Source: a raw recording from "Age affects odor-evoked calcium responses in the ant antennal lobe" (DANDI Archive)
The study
The authors image calcium in the antennal lobe of living clonal raider ants (Ooceraea biroi) of about two weeks (nurse-like) or two months (forager-like), given general odorants, alarm pheromones or paraffin oil solvent, to ask whether odour coding differs with age.

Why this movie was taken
It is one of many recordings across ants, odours and two concentrations (3% and 48%). This is a 15-day-old worker, clonal line B (ie1-DsRed, ObirOrco-QF2, 15xQUAS-GCaMP6s), given 3% isopropanol, a general odorant, triggered from 2.4 to 7.4 s. GCaMP6s reports calcium in Orco-positive olfactory sensory axons in the glomeruli. Two-photon imaging of the right antennal lobe; up is lateral, right is anterior, though the picture may be rotated or mirrored. Top row: mean of 4 planes, 25-70 µm deep; bottom row: mean of 4 planes, 85-130 µm, with separate intensity contrast. Left: fluorescence; right: dF/F against the first 3 volumes (dark grey none, brighter a rise, black a fall). 40 volumes, 1.21 s apart, 0 to 47.18 s; 0.385 µm per pixel. Only 8 of 33 planes are used, so other glomeruli are missed. Planes are aligned in x and y only; depth shifts can cause flicker or mottling, and bleaching is uncorrected.

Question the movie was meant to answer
Does calcium in the antennal lobe change when isopropanol is given, and if so where, when and for how long?

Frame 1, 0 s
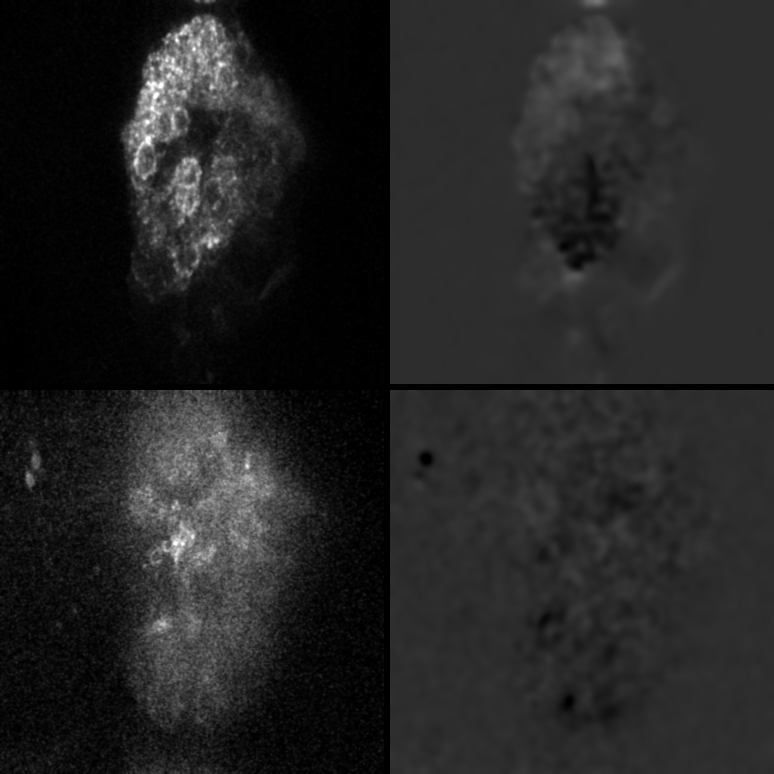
The antennal lobe is the ant's first olfactory relay. Odorants entering antennal sensilla open channels formed by odorant receptors and Orco; the sensory neurons fire, and calcium enters their axon terminals and drives transmitter release. Only these axons carry GCaMP6s, so the signal reports sensory input rather than projection-neuron output. In insects generally, neurons sharing a receptor converge on one glomerulus, and clonal raider ants have roughly 500, so an odour can be read from which glomeruli activate. Here, isopropanol will test which glomeruli this young, nurse-age worker recruits.

The lobe is now in its pre-odour state. In the shallower planes, resting GCaMP6s outlines tightly packed small glomeruli at the presumed lateral end and larger rings elsewhere. The rings probably mark axon terminals concentrated in the glomerular rims, around cores with less labelled axon. The deeper planes are hazier, with a few bright patches, so weak responses there would be harder to assign.

The dF/F is not flat: the lateral part sits slightly above baseline and the central-to-medial part below. Because this volume belongs to its own baseline and precedes the odour, the broad, opposed pattern most likely reflects slight tissue movement in depth, although spontaneous activity cannot be excluded. It is not an isopropanol response.

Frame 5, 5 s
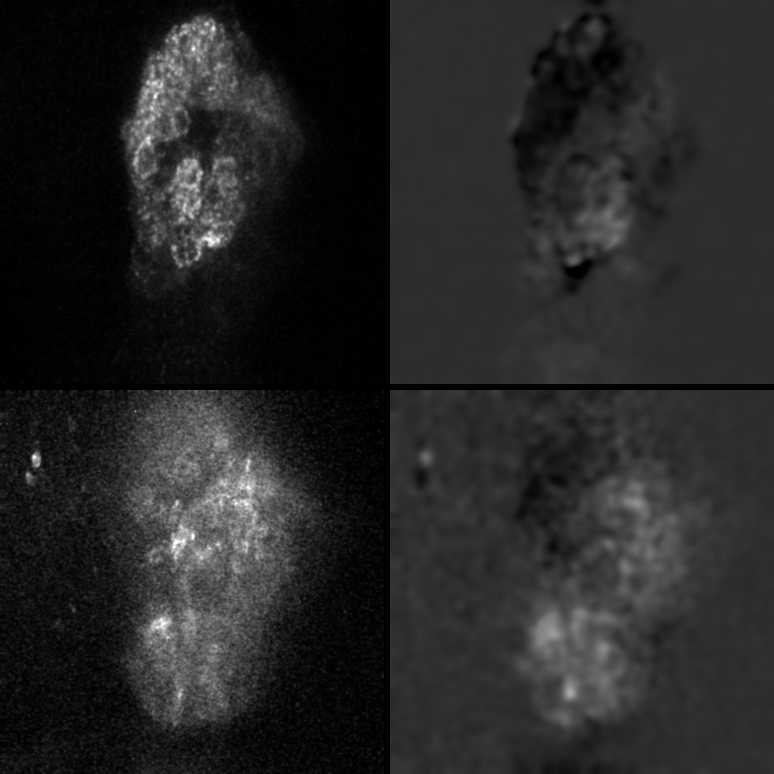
The lobe most likely shifts in depth just after isopropanol is triggered, and no response confined to particular glomeruli can yet be separated from that shift. Little changes at 4 s; by 5 s, the deeper planes show a broad rise across the medial part and along one flank, beside a fall more laterally. In the shallower planes, GCaMP6s signal falls laterally and rises centrally and medially, roughly the reverse of the 0 s pattern.

Resting anatomy changes too: fibre-like axons and faint glomerular outlines sharpen in the deeper planes, while a rim at the shallow medial edge fades. Calcium entry can brighten axons already in view, but would not readily remove one rim while bringing other structures into focus. The ant may have moved, perhaps prompted by the odour or airflow. Sensory calcium could still contribute to the medial rise, since its timing fits the odour, but the small medial spots were already flickering before the trigger. A rise that stays with one glomerulus after the anatomy settles would be stronger evidence.

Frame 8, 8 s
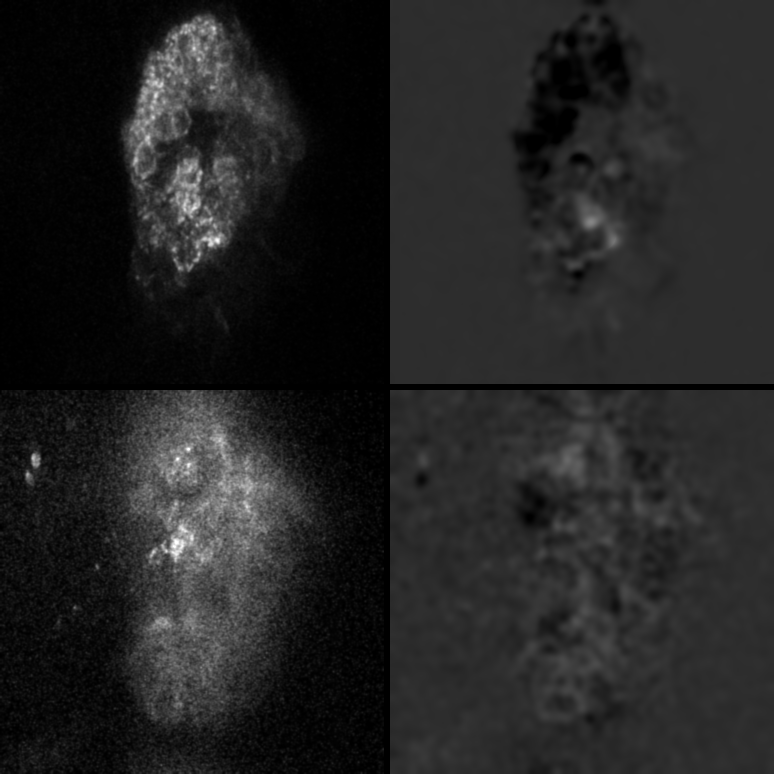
The deeper planes lose their broad medial rise before the odour pulse ends, so any isopropanol response there was brief. GCaMP6s in this part stood about 30% above baseline at 5 and 6 s, fell to about 10% at 7 s, and is close to baseline at 8 s. Its onset suits odour-driven calcium entry, but the fibre-like axons blur as it fades and a punctate lateral glomerulus comes into view, so movement in depth contributes.

The crescent left in one medial glomerulus or rim at 7 s is weaker evidence. The same structure had risen by about a quarter at 1 s and dropped again at 2 s, before any odour, and was already brighter at 5 and 6 s than at 7 s. It probably moves in and out of the sampled planes. GCaMP6s usually decays over a second or more, so loss within one volume also fits movement better than falling calcium.

In the shallower planes, a rise of about 30% beside the central glomeruli stays in nearly the same place from 6 to 8 s, making sustained sensory input plausible there. The lateral glomeruli dim further as a group. Presynaptic inhibition could lower axonal calcium, but a fall that began as the anatomy changed need not be neural.

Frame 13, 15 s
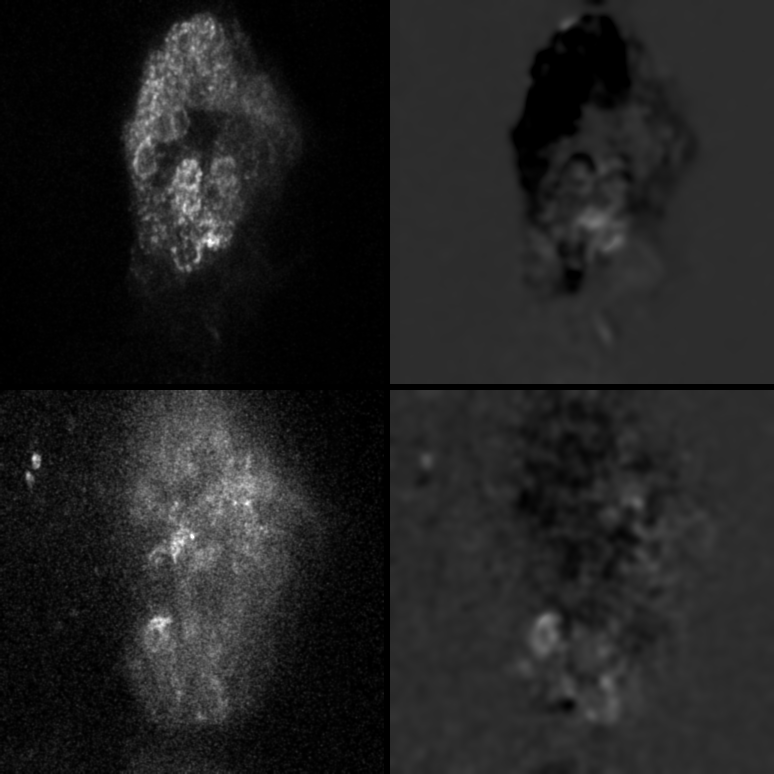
The lobe appears to shift back in depth after the odour has ended, carrying glomeruli in and out of the sampled planes. In the deeper planes, the punctate lateral glomerulus seen at 8 s fades by 13 s, while a medial glomerulus emerges and by 15 s forms a clear ring in dF/F. The faint rim at the shallow medial edge fades again too, as it did around 5 s.

This return is a useful comparison with the odour period. The deeper medial axons now lie much as they did at 5 and 6 s, yet their signal is only about 5 to 7% above baseline, against about 30% then. Position alone may therefore not explain the earlier broad rise, and a brief sensory response to isopropanol remains possible. The whole shallow lobe has dimmed by nearly a fifth meanwhile, so the comparison is not clean.

The ring arises about 6 s after the trigger closes, as neighbouring anatomy changes, and is probably the structure behind the 7 s crescent. The shallow rise beside the central glomeruli spreads at 10 s, nearly vanishes at 11 s, then returns by 15 s without odour, so sustained input there looks less likely. The lateral fall eases at 11 s before deepening, so steady bleaching alone cannot explain it.

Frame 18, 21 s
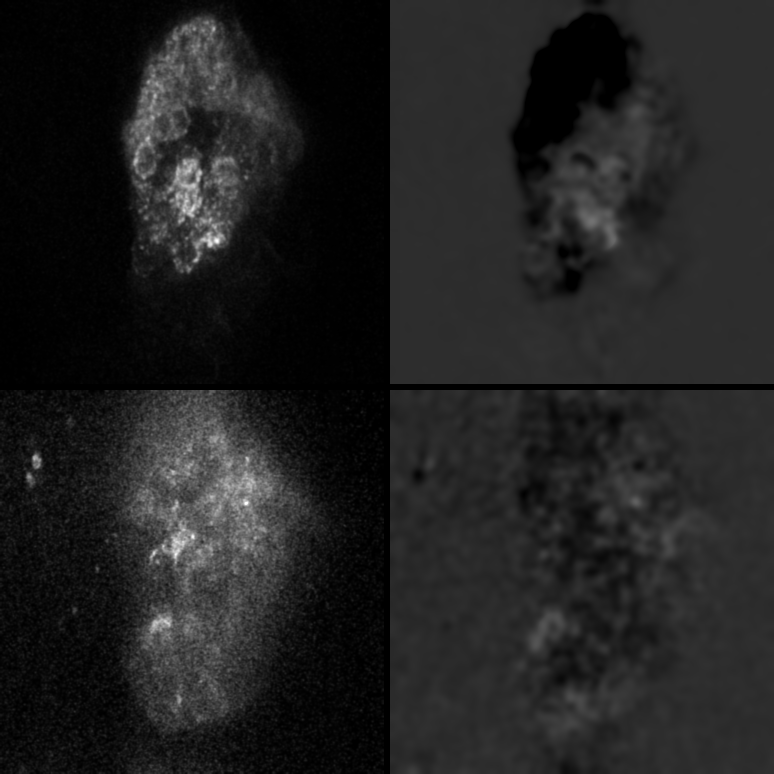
The antennal lobe keeps rocking in depth well after the odour, with no sign of a renewed sensory response. The medial glomerulus that formed a ring in the deeper planes disappears by 16 s, falling below baseline, then returns from 18 s, peaks at 19 s and weakens by 21 s. While it is faint, punctate glomeruli sharpen in the lateral part, most clearly at 17 s. The same exchange accompanied the loss of the crescent at 8 s, so this repeat strengthens the view that the crescent came from movement. Spontaneous firing could modulate one glomerulus, but would not readily bring others into focus as it dims.

In the shallower planes, the central-to-medial rise weakens at 16 s and is strong again by 19 s, more than 11 s after the pulse, so it is not tied to isopropanol delivery. The lateral glomeruli sink to nearly 40% below baseline. Other recordings of this ant dim by only about 10 to 15% overall by this time, so bleaching probably accounts for a smaller part. The lateral glomeruli also lose some of their punctate detail, while the medial end keeps its own. Lower calcium would dim axons without blurring them, so a shift in depth, or something clouding the light path over the lateral lobe, fits better; suppressed sensory calcium cannot be ruled out.

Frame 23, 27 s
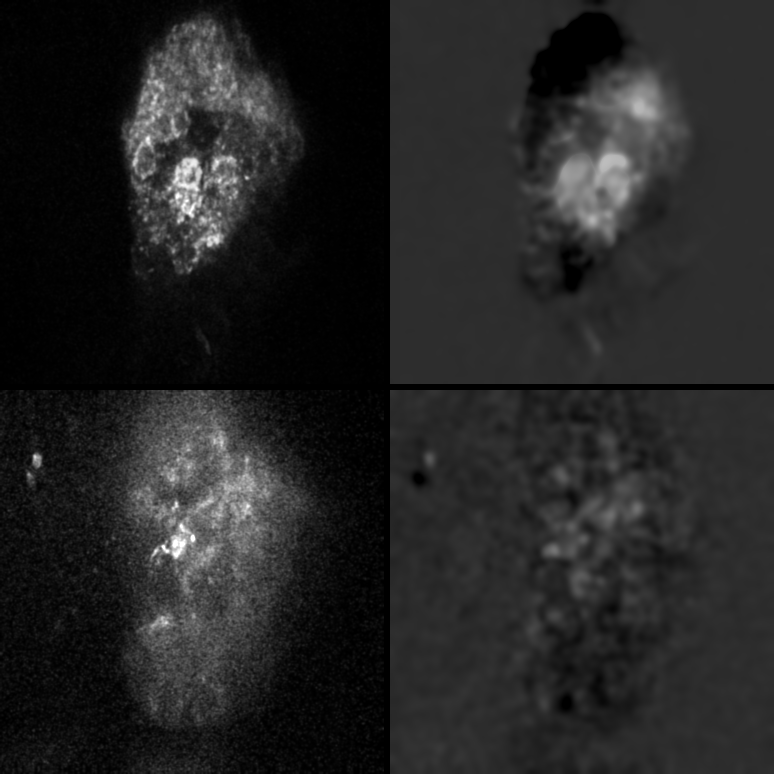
Two central glomeruli in the shallower planes now show the clearest glomerulus-shaped rise so far, though it begins about 15 s after the isopropanol trigger closes. GCaMP6s signal builds over several volumes from about 23 s, and by 27 s it stands some 50 to 60% above baseline and largely fills both outlines.

Movement in depth is a poor explanation for this rise. The rims and fine texture of the central pair match earlier volumes about as closely as neighbouring volumes match each other, yet the pair is roughly 1.4 times brighter. The same terminals are therefore giving more light. Calcium entering them, perhaps through spontaneous firing, could do this; so could a clearer light path. The odour pulse is an unlikely direct cause.

The change is also spreading. The anterolateral flank, still below baseline at 22 s, is up by nearly half at 27 s, and the lateral fall starts to ease. In the deeper planes, fibre-like axons sharpen as the medial glomerulus fades after 22 s, so the smaller depth movements continue beneath the larger change. Bleaching does not reverse like this, but recovery from suppressed sensory calcium could.

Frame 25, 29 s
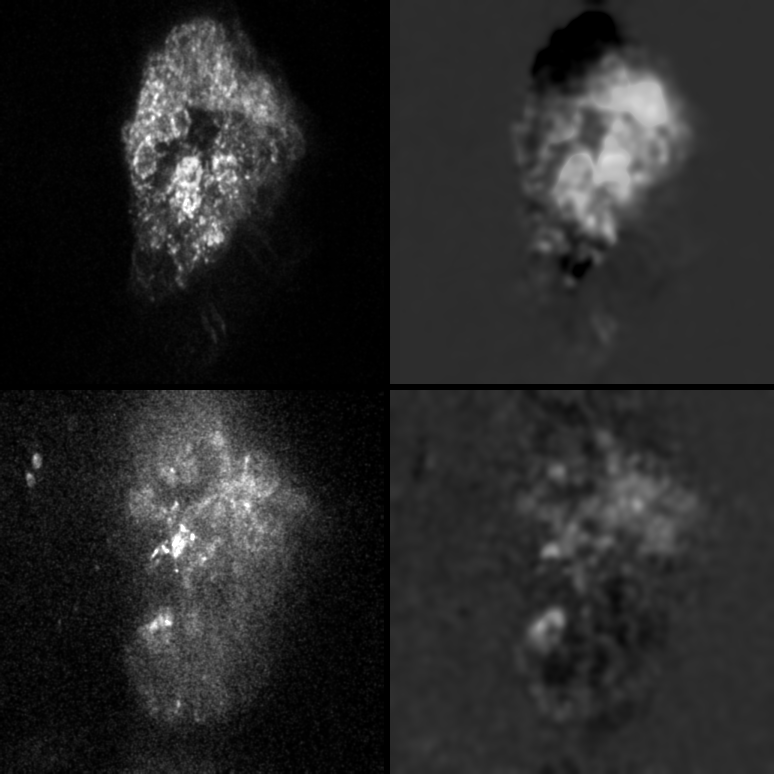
A large brightening spreads from the central glomeruli across the anterior half of the lobe, more than 20 s after the isopropanol trigger closed. In the shallower planes, the anterolateral flank reaches about 80% above baseline at 28 s and doubles its starting signal by 29 s, while small rings emerge farther along the anterior edge. The anterolateral glomeruli keep much the same fine pattern as in early volumes, so depth movement cannot account for most of the rise.

The spread is slow and orderly, reaching the central pair before the anterolateral flank, with the lateral glomeruli still below baseline. Spontaneous sensory firing that recruits neighbouring glomeruli in turn could produce such a front. So could something shading the lobe and now clearing, because the anterolateral tissue was dim and hazy at the start and gains sharpness as it brightens. The movie cannot decide directly between these.

Smaller movements ride on top. One central glomerulus dips at 28 s and recovers at 29 s, and thin strands just medial to the lobe vanish and return over the same volumes. In the deeper planes, the medial glomerulus reappears and the anterior flank rises by about a quarter, so the brightening is not confined to the shallow lobe.

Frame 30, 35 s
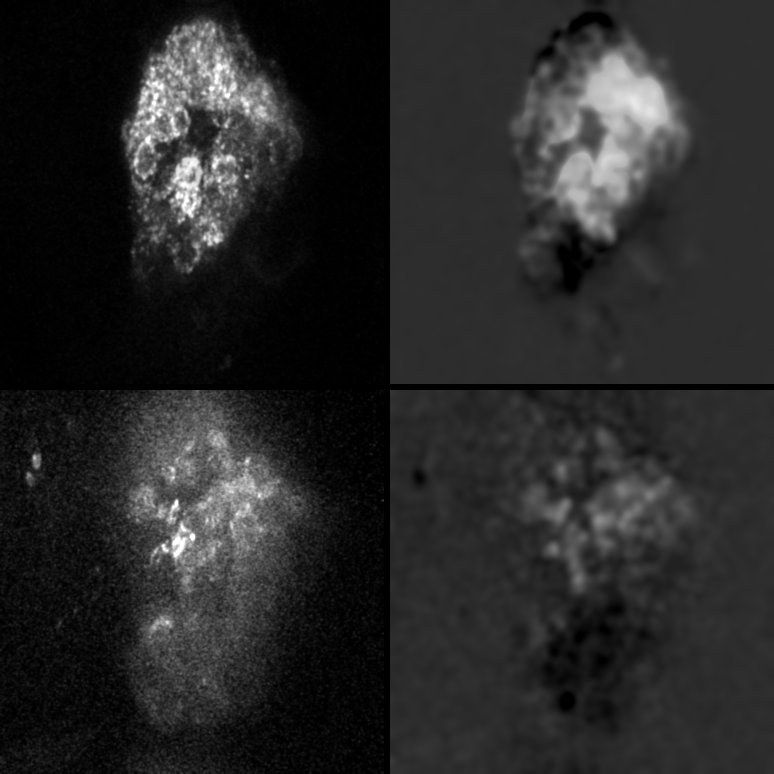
The brightening reaches the lateral glomeruli and then levels off, about 25 s after the isopropanol trigger closed. In the shallower planes, the lateral regions climb from more than 10% below baseline at 29 s to about 15% above it by 33 to 35 s, leaving only a thin dark band along the outer edge. The anterolateral flank settles near 2.4 times its starting signal. Half of the rise came at about 26 s in the central pair, 27 s anterolaterally and 29 to 30 s laterally, so the change crossed the lobe from its centre to its lateral end in a few seconds.

Tilting would trade signal between the two ends, but the medial end loses only a little while the shallow lobe as a whole rises to about a third above baseline. The fine lateral pattern closely matches that of early volumes despite the brighter signal. The terminals are therefore giving more light where they lie, through higher calcium or a clearer light path.

The deeper planes still show ordinary movement: the medial glomerulus flickers, thins to a ring at 33 s and is lost by 35 s as surrounding tissue drops below baseline, while the anterior rise peaks around 33 to 34 s and then weakens.

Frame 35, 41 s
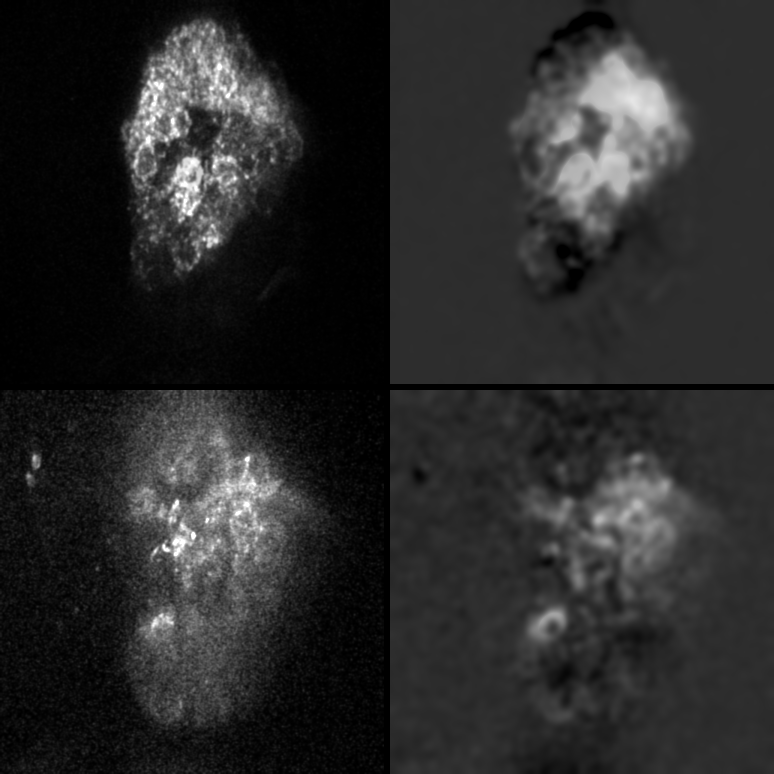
The shallow lobe holds its raised signal, about 30 s after the isopropanol trigger closed, while small depth movements continue around it. The anterolateral flank stays near 2.4 times its starting level and the two central glomeruli remain 60 to 90% above theirs, with almost no decay. A brief burst of firing would let GCaMP6s decline over a few seconds, so this plateau needs either continuing calcium entry or a lasting change in how much light the tissue returns.

In the deeper planes, the medial glomerulus is barely detectable at 36 s, reappears at 38 s and is a clear ring by 41 s. As it returns, the deeper lateral tissue, raised at 36 s, drops below baseline. This repeats the exchange seen around 16 to 19 s, so the ring's visibility probably follows depth more than sensory firing. Its hollow shape fits terminals concentrated in the rim.

The same movement touches the shallower planes: the lateral fall widens slightly, the faint medial rim regains signal, and a patch just medial to the central pair flickers. The deeper anterior rise dips at 39 s and strengthens by 41 s, revealing small rings. These flickers are small beside the steady plateau, and movement need not explain both.

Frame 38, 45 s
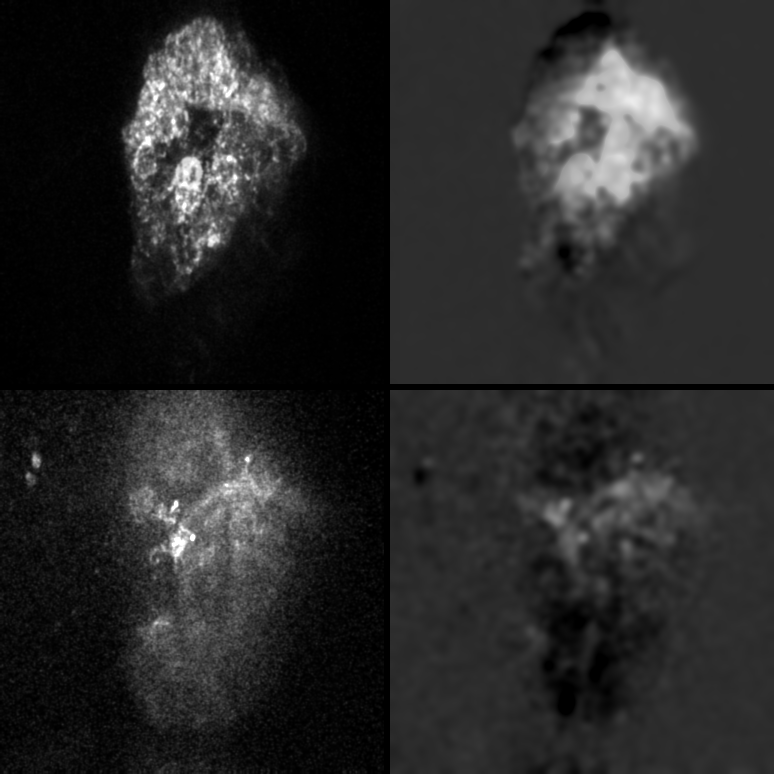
The lobe most likely makes another abrupt shift in depth, about 38 s after isopropanol ended, and the large sustained rise comes through it unchanged. In the deeper planes, the medial glomerulus opens from a ring into a crescent at 42 and 44 s, then is lost by 45 s as the surrounding medial tissue drops well below baseline. This odour-free passage resembles the 7 to 8 s loss, further weakening that crescent as an isopropanol response. The deeper lateral tissue brightens at 44 s while the crescent persists, then both fall together. The simple exchange described at 41 s therefore does not always hold; deformation or tilting about more than one axis is more likely.

In the shallower planes, the raised band between the central pair and the anterolateral flank broadens at 45 s, the patch just medial to the pair dims, and the medial fall shrinks to a small area. Yet the anterolateral flank stays about 2.5 times its starting level and the central pair remains strongly raised. Depth movement thus affects the medial and deep structures most, while the sustained rise needs another cause. Its late start still argues against a direct response to isopropanol.

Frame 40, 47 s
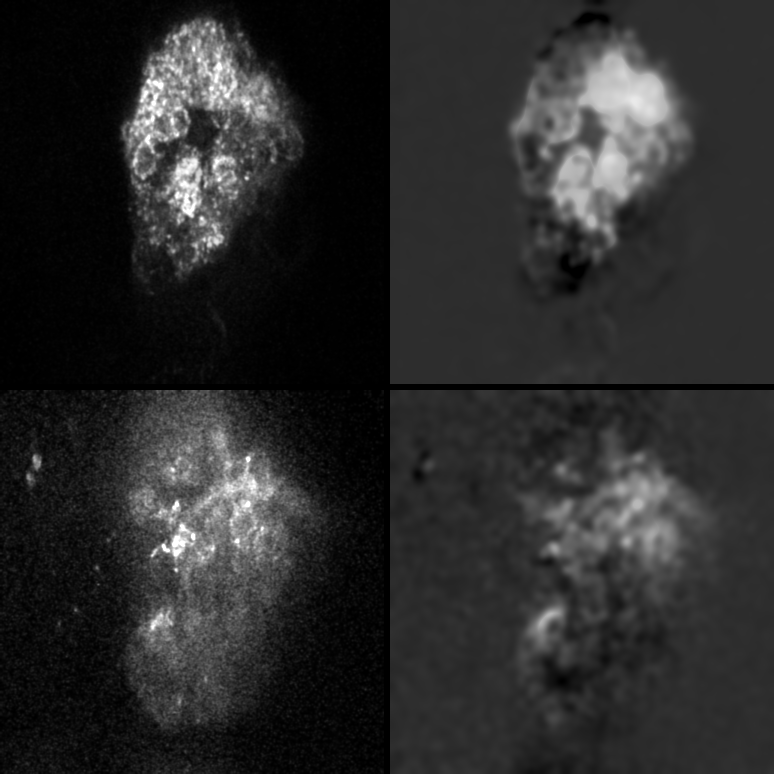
The antennal lobe swings back within a volume or two, so the shift at 45 s was a brief jolt rather than a lasting new position; head muscles or haemolymph pumping might drive such movement, but neither is visible here. In the deeper planes, the medial glomerulus returns as a crescent at 46 s and persists at 47 s, about 39 s after isopropanol ended. As it returns, the anterior rise spreads and small rings sharpen within it. In the shallower planes, glomerular rims sharpen, the broad central-to-anterolateral band breaks up, and the medial fall widens again.

The sustained rise is still present at the end, with the anterolateral flank about 2.5 times its starting signal. In two other recordings of this ant the same region is bright from the start, so this rise may return a dimmed lobe to its usual level rather than mark unusually strong firing. A light path that cleared would explain that and the gain in sharpness; recovering sensory calcium remains possible.

The recording ends without a rise that can be assigned to 3% isopropanol by both place and timing. The brief deeper rise at 5 to 6 s is the best candidate. A weak response, or one in unsampled planes, remains possible, so this is an unresolved result rather than evidence that these sensory neurons ignore the odour.

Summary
Odorants open Orco-containing receptor channels in antennal sensory neurons; the neurons fire, and calcium enters their axon terminals in the antennal lobe glomeruli. GCaMP6s here reports that input, not the output of projection neurons. Two kinds of change run through the movie. The first is flicker from small movements in depth: a deep medial glomerulus brightens at 1 s, before the odour, again at 5 to 7 s, and repeatedly until 47 s. During the pulse, the deeper medial part also rises broadly by about 30% at 5 and 6 s and is near baseline by 8 s. The lateral glomeruli meanwhile dim, reaching about 40% below baseline by 21 s. The second change is much larger. From about 23 s the two central glomeruli brighten, then the anterolateral flank, then by 29 to 30 s the lateral glomeruli. The anterolateral flank reaches about 2.5 times its starting signal and stays there to the end, while the medial end hardly gains. Fine glomerular patterns match those of early volumes, so depth movement does not explain most of this rise. Either sensory calcium rose slowly and stayed high, or the light path over the lobe cleared.

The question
This movie does not answer the question clearly. The best-timed candidate is the broad rise in the deeper medial part and anterior flank, which starts about 2 s after the trigger and lasts about two volumes. At 13 to 15 s the deeper medial anatomy is similar but only about 5 to 7% above baseline, so movement may not explain all of it; my confidence in a calcium response is still low, because anatomy changed at its onset and it faded before the trigger closed. The deep medial crescent is not good evidence, because it also flickers without odour. The shallow rise beside the central glomeruli at 6 to 8 s also returns later. The large late rise begins about 15 s after the trigger closed, too late to be a likely direct response, and another recording of this ant with the same odour shows nothing like it. A weak response, or one in unsampled planes, remains possible.

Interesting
First, the late rise sweeps from the centre of the lobe to its lateral end in a few seconds and then holds. The anterolateral tissue starts unusually dim and hazy compared with two other recordings of this ant, and sharpens as it brightens. Something that shaded or blurred the lobe and then cleared fits this best, but my confidence is only moderate; spontaneous firing or recovery from suppressed calcium could contribute. An activity-independent label in the same axons would separate these.

Second, the lobe seems to move repeatedly, including before the odour. Antennal or mouthpart muscles, or haemolymph pumping, might drive it. I am fairly sure of movement but not of its cause, and one trial cannot show that odour triggers it. Filming the appendages during odour and solvent trials, with three-dimensional alignment of all 33 planes, would test this.

Third, many larger glomeruli have bright rims and dim cores, and a dark zone beside the central pair persists throughout. Sensory terminals probably occupy the rims, while the dark zone may hold other neurites or Orco-negative tissue. I am moderately sure of the first and unsure of the second. Staining for synapses and filling projection neurons would show what occupies each.

